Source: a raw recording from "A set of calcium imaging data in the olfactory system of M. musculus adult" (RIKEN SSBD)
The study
In vivo two-photon GCaMP imaging of the adult mouse olfactory system, from sensory neurons to mitral/tufted cells, comparing activity during nasal airflow and during odors at several dilutions.

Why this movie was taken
It is one recording of a series, not chosen for what it shows and possibly uneventful. The file name suggests field of view 1, trial 7 (inferred). A living, tracheotomized mouse expresses GCaMP3 (brighter when calcium rises) in olfactory bulb mitral/tufted cells, probably dendrites in glomeruli (inferred). Artificial sniffing, one cycle per 0.6 s (inferred). Odor: ethyl hexanoate 1:100 (from the file label), for 12 s. Stimulus times were not recorded; onset near 55 s, hence end near 67 s, is inferred from signal timing in sampled trials of the series. Both panels show the same 453 x 24 µm strip, 0.66 µm per displayed pixel. Top: gray fluorescence, lightly smoothed. Bottom: dF/F against the 48-53 s mean, 4 µm blur: black no change, red +30%, yellow +80%, white +150% or more, blue -25%, cyan -50%. Detector offset was not subtracted, so percentages are approximate. 272 frames, 0.103 s apart, each averaging 3 scans, cover 48.0-75.8 s of an 81 s recording. No motion or bleaching correction.

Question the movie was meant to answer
Does fluorescence along this strip change around the odor exposure, and if so where, when and in which direction?

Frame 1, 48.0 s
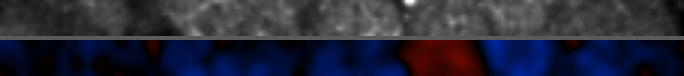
The strip probably crosses several glomeruli of the olfactory bulb, where mitral and tufted cells spread their apical dendritic tufts. In each glomerulus, axons of sensory neurons expressing one odorant receptor release glutamate onto those tufts, while periglomerular and short-axon cells adjust the gain and inhibit neighbours. Depolarization lets calcium into the dendrites and GCaMP3 brightens, lagging the electrical activity by a fraction of a second. In other work, airflow alone can drive this pathway, because sensory neurons also respond to mechanical stimulation (PMC7198493), and it does so in only some glomeruli (PMC13116878), so tufts can follow each sniff without odor. Ethyl hexanoate, a fruity ester, should add receptor-specific drive, exciting some glomeruli and perhaps suppressing others through inhibition.

Odor is not expected until about 55 s, so this is the pre-odor state, presumably under artificial sniffing. The tissue is already uneven: mottled neuropil patches separated by darker gaps look like neighbouring glomeruli. One domain, about 50 µm wide, stands roughly 10% above its own 48-53 s mean, while the domain beside it sits about 10% below and much of the strip slightly below theirs. That sharp-edged contrast suggests one glomerulus's tufts are at a calcium peak, spontaneous or airflow-driven; a single frame cannot tell which, nor exclude slight tissue movement.

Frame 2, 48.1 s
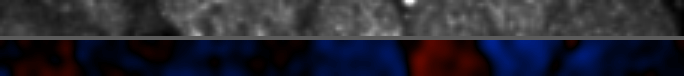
The same glomerulus-sized domain keeps its raised calcium, and the domains on either side stay below their own means, so the contrast noted at 48.0 s is not single-frame noise. Persistence over 0.1 s is what GCaMP3 would give: in other work its fluorescence takes a few hundred milliseconds to fall after calcium entry (about 0.2 s in heart cells, PMC4630588), so the signal may outlast the firing that caused it. Two successive frames cannot show whether these tufts are still being driven or only relaxing, nor whether the neighbours are inhibited or simply between their own peaks.

Elsewhere the tufts change little. The dim neuropil at the near end of the strip, two domains away from the sharp gap, drifts from slightly below to slightly above its mean, but this is weak and no larger than frame-to-frame flicker. With odor not expected for about 7 s, this is still baseline activity, and following it across a 0.6 s sniff cycle would test whether airflow paces it.

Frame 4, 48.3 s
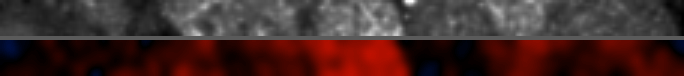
The tufts in the glomerulus-sized domain just before the sharp gap take up calcium quickly, going from below their mean to roughly 20% above it in about 0.2 s. Their bright processes intensify without shifting, which favours a real dendritic calcium rise over sideways movement. Most other domains rise more weakly, while the one beyond the gap, raised until now, falls back to about its mean. These opposite changes argue against a uniform brightness drift.

Neighbouring glomeruli therefore peak at different moments. A burst of sensory-axon glutamate that depolarizes the tufts and opens calcium channels would rise this fast. With odor still about 7 s away, airflow is the likeliest drive, and in other work glomeruli lock to different phases of the sniff. The earlier dips now look more like troughs between peaks than sustained inhibition, although brief inhibition remains possible. Repetition every 0.6 s would support pacing by airflow; one rise cannot show it.

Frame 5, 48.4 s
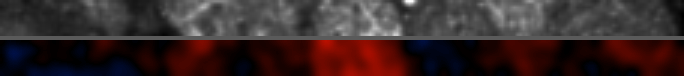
The tufts in the glomerulus before the sharp gap have stopped gaining calcium: most of the domain stays about 15-25% above its mean, but the part nearest the gap slips back by several percent. The rise is therefore levelling off after about 0.2 s, as expected if a brief burst of sensory-axon glutamate has ended and pumps and exchangers are starting to clear dendritic calcium. The uneven fall could mean that dendrites of different mitral or tufted cells within one glomerulus are driven unequally. However, it is fast for GCaMP3, so noise or slight pulsation of the tissue may contribute, although the bright processes hold their places.

The weaker rises elsewhere are mostly fading, and the glomerulus beyond the gap dips slightly below its mean. Part of the previous frame's broad, weak rise may thus have been shared flicker; the strong response before the gap outlasts it, which supports a local calcium signal.

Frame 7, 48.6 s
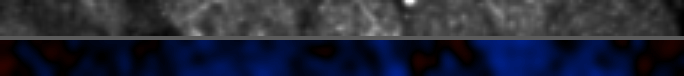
The tufts in the glomerulus before the sharp gap lose their calcium signal, falling from about 20% above their mean to roughly at or just below it in 0.2 s. The side nearest the gap leads throughout and ends lowest, so the uneven decline noted at 48.4 s is more than single-frame noise; probably its dendrites received weaker or earlier-ending drive. Pumps, exchangers and buffering would clear calcium once sensory-axon glutamate release stops.

The weaker rises elsewhere had mostly gone a frame earlier, and a glomerulus farther beyond the gap now sits about 10-15% below its mean. Since that mean includes peaks, this may be a trough between sniffs and need not be inhibition. The fall is steep for GCaMP3 and nearly strip-wide, so slight axial movement may contribute, although the processes hold their places. From trough to trough, the strongest glomerulus took roughly 0.5 s, compatible with a 0.6 s sniff, but one cycle cannot establish pacing.

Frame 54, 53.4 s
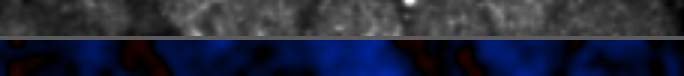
The mitral/tufted tufts are still in their pre-odor state. Over nearly 5 s no glomerulus has moved to a lasting higher or lower calcium level, and the strip again sits in a trough, with most domains modestly below their means. What continues is the rhythm. In the latest cycle the glomerulus before the gap climbs within about 0.3 s from about 13% below its mean to about 13% above it, then sinks back, trough to trough in about 0.6 s. The farther glomeruli beyond the gap rise with it, while the domain immediately past the gap barely moves in this cycle; its weak, irregular pulses have tended to peak about 0.15 s later than those of its neighbour.

The rhythm has repeated through the whole baseline at 0.60 s per cycle, matching the artificial sniff. This strengthens the case for airflow pacing, probably through mechanically evoked glutamate release from sensory axons, and makes the 48.6 s dip more likely a trough. The lagging domain may receive later input or be delayed by brief inhibition. Activity borders follow glomerular edges and processes hold their places, favouring calcium, though axial pulsation remains possible.

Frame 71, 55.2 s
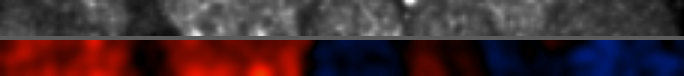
Mitral/tufted tufts in two neighbouring glomeruli on the near side of the strip have begun a strong calcium response, probably to ethyl hexanoate. Within 0.1 s they jump from about their means to roughly 15-20% above them, near 30% in spots, and the signal stops at the dark gap between them and at the border with the glomerulus before the sharp gap.

Airflow alone explains this poorly. In the same cycle these tufts had risen only weakly with that glomerulus at about 54.9 s and had fallen back before jumping, and they now exceed every earlier airflow peak. The strongest airflow follower is now slightly below its mean, in its usual trough. So the new drive is selective, as expected if the odor activates sensory axons carrying matching receptors. The timing fits the inferred onset, but no stimulus record confirms it, and one frame cannot show persistence.

The domain just past the gap bottoms and peaks about 0.1-0.2 s after its neighbour, favouring delayed airflow input over sustained inhibition.

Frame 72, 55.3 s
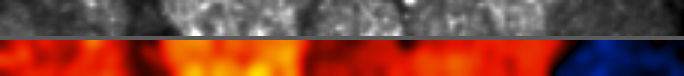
Mitral/tufted tufts in most glomeruli along the strip are now taking up calcium, so the drive seen at 55.2 s has broadened as well as strengthened. The second glomerulus to respond leads, roughly tripling within 0.1 s to about 50-55% above its mean, with spots near 70%. The first rises less, from about 17% to 30%. The glomerulus before the sharp gap swings from just below its mean to about 20% above it, and the two domains past the gap reach roughly 30-40%.

The selectivity noted at 55.2 s was thus partly a difference in timing. Ethyl hexanoate probably excites several receptor types, with the best-matched sensory axons releasing glutamate soonest and hardest. The next airflow input may add to the rise, especially before the gap, where it only matches the tallest earlier airflow peak; the other responding domains now far exceed theirs.

Tufts in the far-end neuropil stay about 5-10% below their mean behind a sharp border, arguing against a strip-wide brightness or focus change. They may be unresponsive, delayed or inhibited; one frame cannot say.

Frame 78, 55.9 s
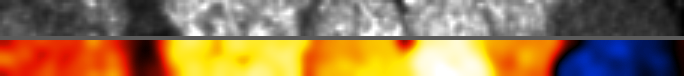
Mitral/tufted tufts are now responding in sniff-sized pulses, probably because each airflow cycle brings a fresh pulse of ethyl hexanoate to the sensory neurons. The two first-responding glomeruli fall to a trough at 55.7 s, then rebound to roughly 40% and 90% above their means, about 0.6 s after their previous rise. The glomerulus before the sharp gap peaks later, near 55.6 s, and troughs near 55.8 s. Under airflow alone these three glomeruli peaked almost together; now the first two lead by about 0.2 s, so the odor has shifted glomerular phases within the sniff, as earlier receptor activation would do.

The domain just past the gap behaves differently: it climbs from about 40% to over 100% by 55.6 s, then holds and creeps upward without a clear trough. Its sensory axons may release glutamate through the whole cycle, or calcium may stay high enough that GCaMP3 hides the modulation.

Far-end tufts remain about 10% below their mean for a full cycle, making a delayed response or sniff trough less likely. Lateral inhibition through periglomerular or short-axon cells is plausible, but lost airflow drive would look similar.

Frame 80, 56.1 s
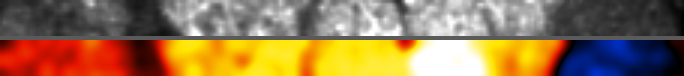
Mitral/tufted tufts in different glomeruli are passing their calcium peaks in sequence within one sniff. The two first-responding glomeruli are already relaxing, from about 40% to near 30% above their means in the first and from about 90% to 75% in the second. Meanwhile the glomerulus before the sharp gap climbs from roughly 70% to 85%, and the farther one beyond the gap also rises. These opposite changes, with processes holding their places, again favour staggered input over a focus shift. Sensory axons of different receptor types probably release glutamate at different latencies, though local inhibition could shape the order too.

The domain just past the gap climbs further, to about 150% across much of its width, where the scale saturates. Calcium entry there still outpaces clearance, so new drive is arriving; the earlier plateau was only a pause.

Far-end tufts stay about 10% below their mean, unmoved by their neighbours' growing response. This fits sustained inhibition or lost airflow drive, without separating them.

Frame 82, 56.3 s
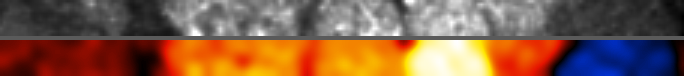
Mitral/tufted tufts are entering the trough of their second odor-driven sniff, as calcium clearance overtakes entry in every responding glomerulus. The order of decline follows the order of activation. The first two glomeruli lead, the first roughly halving to about 15% and the second slowing near 55%. The one before the sharp gap barely falls until 56.2 s, then drops to about 55-60%. This trough comes about 0.6 s after the 55.7 s one, supporting airflow-paced, staggered glutamate release.

The domain just past the gap holds at the top of the scale through 56.2 s, then slips to roughly 125-145%, though saturation could hide an earlier decline. Its calcium therefore does fall within a cycle, making the continuous sensory input suggested at 55.9 s less likely; probably its drive is strong and late.

Far-end tufts stay 10-20% below their mean while the others fall, arguing against a shared focus change. Suppression that outlasts single sniffs remains plausible, but so does lost airflow drive.

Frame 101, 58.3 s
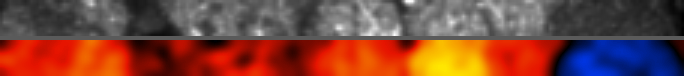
Ethyl hexanoate drive is no longer maintained equally. Over about three sniffs, the second glomerulus to respond loses most of its mitral/tufted response: its trough drops from about 55% above its mean to near 10%, and in the latest cycle its calcium falls almost steadily from 57.6 to 58.1 s, with only a slight upturn by 58.3 s. The first glomerulus still pulses fully, from about 45-50% to 15-20% and up again, so failing odor delivery or a strip-wide focus change explains this poorly. Receptor-specific sensory adaptation, presynaptic inhibition of the axon terminals or growing lateral inhibition could all weaken this glomerulus.

The domain just past the gap also declines, peaking near 110% instead of 150% or more, while the one before the gap still peaks near 75-80% but sinks to about 35-40% between pulses. Far-end tufts stay 10-20% below their mean through every cycle phase, supporting suppression sustained over seconds.

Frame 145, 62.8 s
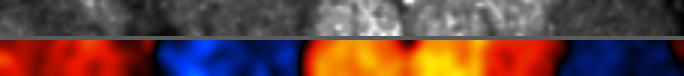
Mitral/tufted tufts in the second glomerulus to respond have gone from excitation to suppression. Their calcium fell through the pre-odor mean at about 59 s and now stays about 10-15% below it on average through a whole sniff, deepest (near 25%) in the half nearer the first glomerulus, with at most a pulse of a few percent, although odor is probably still present. The first glomerulus keeps pulsing, from about 15% to 45%, so general bleaching or failed odor delivery explains this poorly. This extends the 58.3 s loss: adaptation limited to the odor response would only return these tufts to baseline, so ongoing drive must also have been lost or inhibition added. In other work, airflow and odor responses share the sensory neurons' cAMP pathway (PMC7198493), so strong adaptation or depolarization block there could silence both; lateral inhibition is the alternative.

Around the gap, the glomerulus before it still cycles between about 30% and 60%. The domain past it now peaks near 65% rather than 110%, again a partial decline. The staggered order persists, so sniff timing survives these gain changes. Far-end tufts remain about 10% below their mean, slightly less suppressed than before.

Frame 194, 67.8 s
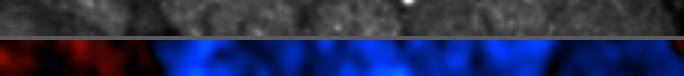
Ethyl hexanoate drive to the mitral/tufted tufts is ending, close to the inferred odor offset. The glomerulus before the gap and the domain past it, still about 20-25% above their pre-odor means at 67.2 s, sink across one sniff-length to roughly 15-20% below; the first glomerulus slides to about 5-10% above without its usual pulse, the last having come at 66.8 s. Fading sensory-axon glutamate release would let calcium clearance dominate.

The undershoot suggests that airflow drive, which contributed to the pre-odor mean, has not recovered. Sensory adaptation or lingering inhibition could cause this; bleaching is unlikely to be the main cause, because the drop takes about half a second and the first glomerulus and the far end stand close to their means. The second glomerulus stays suppressed at about 15% below, so its suppression outlasts the response of its neighbours.

The far-end tufts instead rise from about 13% below to near their mean at 67.5 s, then dip to about 8% below. This contrary change argues against a shared focus shift and may be the first returning airflow pulse as suppression eases, though one weak rise cannot establish recovery.

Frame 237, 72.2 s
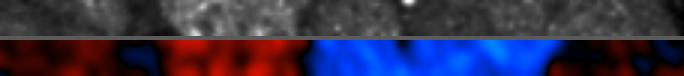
Roughly 5 s after the inferred odor offset, airflow-paced activity has returned, but unevenly. Far-end tufts regained it first: from 68 s on they pulse every 0.6 s, mostly within 10% of their mean and about as strongly as before odor, so the weak rise at 67.5 s does look like early recovery. Mitral/tufted tufts in the second glomerulus to respond stayed about 13% below their pre-odor mean until about 70 s, then climbed over successive sniffs; they now pulse between just above that mean and about 15% above it, slightly more strongly than their weak pre-odor airflow response.

The glomerulus before the gap and the domain past it, excited until odor ended, remain about 20-30% below, the latter almost without pulses. Prolonged drive probably left their sensory neurons adapted, or inhibition persists; bleaching alone would not spare the first glomerulus and the far end, both at or just above their means.

The second glomerulus's rebound could reflect residual ethyl hexanoate: the most sensitive axons, perhaps silenced by depolarization block at high concentration, might fire again as odor thins. Release from inhibition is equally possible. Such opposite, glomerulus-bounded states argue against a shared focus shift.

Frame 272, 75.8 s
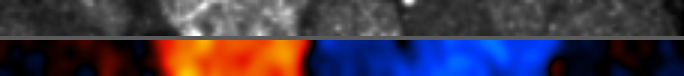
The second glomerulus to respond keeps strengthening its rebound about 9 s after the inferred odor offset, each sniff adding a little until its peaks level off. Its mitral/tufted tufts now swing from about 45% above their pre-odor mean at 75.2 s to roughly 20% at 75.5 s and back up by 75.8 s, one sniff-length. Those peaks are about half its early odor response but several times its weak pre-odor pulse. Residual ethyl hexanoate acting on sensitive axons as they recover from depolarization block would fit, but so would rebound after lifted inhibition.

Airflow pacing is also returning elsewhere. The glomerulus before the gap climbs to only about 7% below its mean at 75.3 s, then falls to about 23% below by 75.7 s; far-end tufts peak with it. The second glomerulus again leads, by about 0.1 s, less than its lead during odor but more than before it, which mildly favours residual odor over airflow alone. The domain past the gap, most strongly driven earlier, stays 20-25% below with little pulse, probably from lasting adaptation or inhibition. The first glomerulus sits near its mean.

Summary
Each glomerulus gathers sensory axons carrying one odorant receptor onto mitral/tufted dendrites, whose calcium GCaMP3 reports. From 48 to 55 s, tufts before the sharp gap and beyond it pulsed weakly, about 10% either side of their mean once per 0.60 s, probably driven by airflow. At 55.2 s two near-side glomeruli jumped first; by 55.9 s all but the far-end tufts were strongly excited, in sniff-sized pulses. The odor also shifted timing: the two near-side glomeruli, almost synchronous with the one before the gap under airflow, now led it by 0.15-0.2 s, as expected if odor-driven glutamate arrives at different latencies.

The responses then diverged. The first glomerulus pulsed steadily, between about 15% and 50%, until about 67 s. The second peaked near 90%, lost most of its response by 58.3 s and lay 10-15% below baseline by 62.8 s. The domain past the gap declined from about 150% to peaks near 65% at 62.8 s and about 40% at the end. Far-end tufts stayed about 10-15% below their mean. After about 67 s the first glomerulus fell to near its mean and the tufts around the gap to 20-25% below theirs, while far-end pulsing resumed by 68 s. The second glomerulus began recovering at about 70 s and rebounded to about 45% by 75.2 s. Adaptation, depolarization block and lateral inhibition are candidate causes; calcium alone does not separate them.

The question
Yes: fluorescence changes clearly around the inferred odor period, in both directions. Most glomeruli brighten from 55.2-55.3 s (strong by 55.9 s), and the first returns toward baseline soon after 67 s. Far-end tufts dim instead (55.9, 58.3 s). The second glomerulus brightens, dims (62.8 s) and brightens again late (72.2-75.8 s). Glomerulus-bounded, opposite changes, with lateral drift below about 1 µm, argue against bleaching, movement or a shared focus shift as the main cause. Three further trials of this odor in the same series repeat the same sequence in the same places.

The movie answers where, when and in which direction clearly, but attribution to ethyl hexanoate only partly: stimulus times were inferred from signals in this series, and no air-only control was available. Slow declines may include some bleaching, though the near-baseline end states of the first glomerulus and the far end leave it little room.

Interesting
1. The second glomerulus goes from excitation to suppression to rebound. High-affinity sensory axons may enter depolarization block, then fire again as odor thins; inhibition followed by release would look similar, and in other work the most sensitive glomeruli are often held down at high concentration, which a model attributes to inhibition (PMC11908152). The sequence is clear and repeats across trials, the mechanism speculative. Test: image sensory axon terminals across dilutions; block should weaken at lower concentration.

2. Far-end tufts fall 10-15% for nearly the whole odor period and almost lose their pulses, from about 5% to 1% in amplitude. This could be lateral inhibition or lost airflow drive. Confidence is high in the decrease, low in the cause. Test: compare terminal and tuft calcium, then block GABA receptors locally or stop airflow; a fall in tufts but not terminals would favour postsynaptic inhibition.

3. Odor reorders the phases at which glomeruli peak within the sniff, and the new order then holds while amplitudes change, so timing might carry odor identity robustly. Confidence is fairly high that the shift occurs, since it averages over many cycles and repeats across trials, but one odor at one dilution cannot show what it encodes. Test: image faster with recorded airflow, varying odor, concentration and sniff rate over repeated trials.

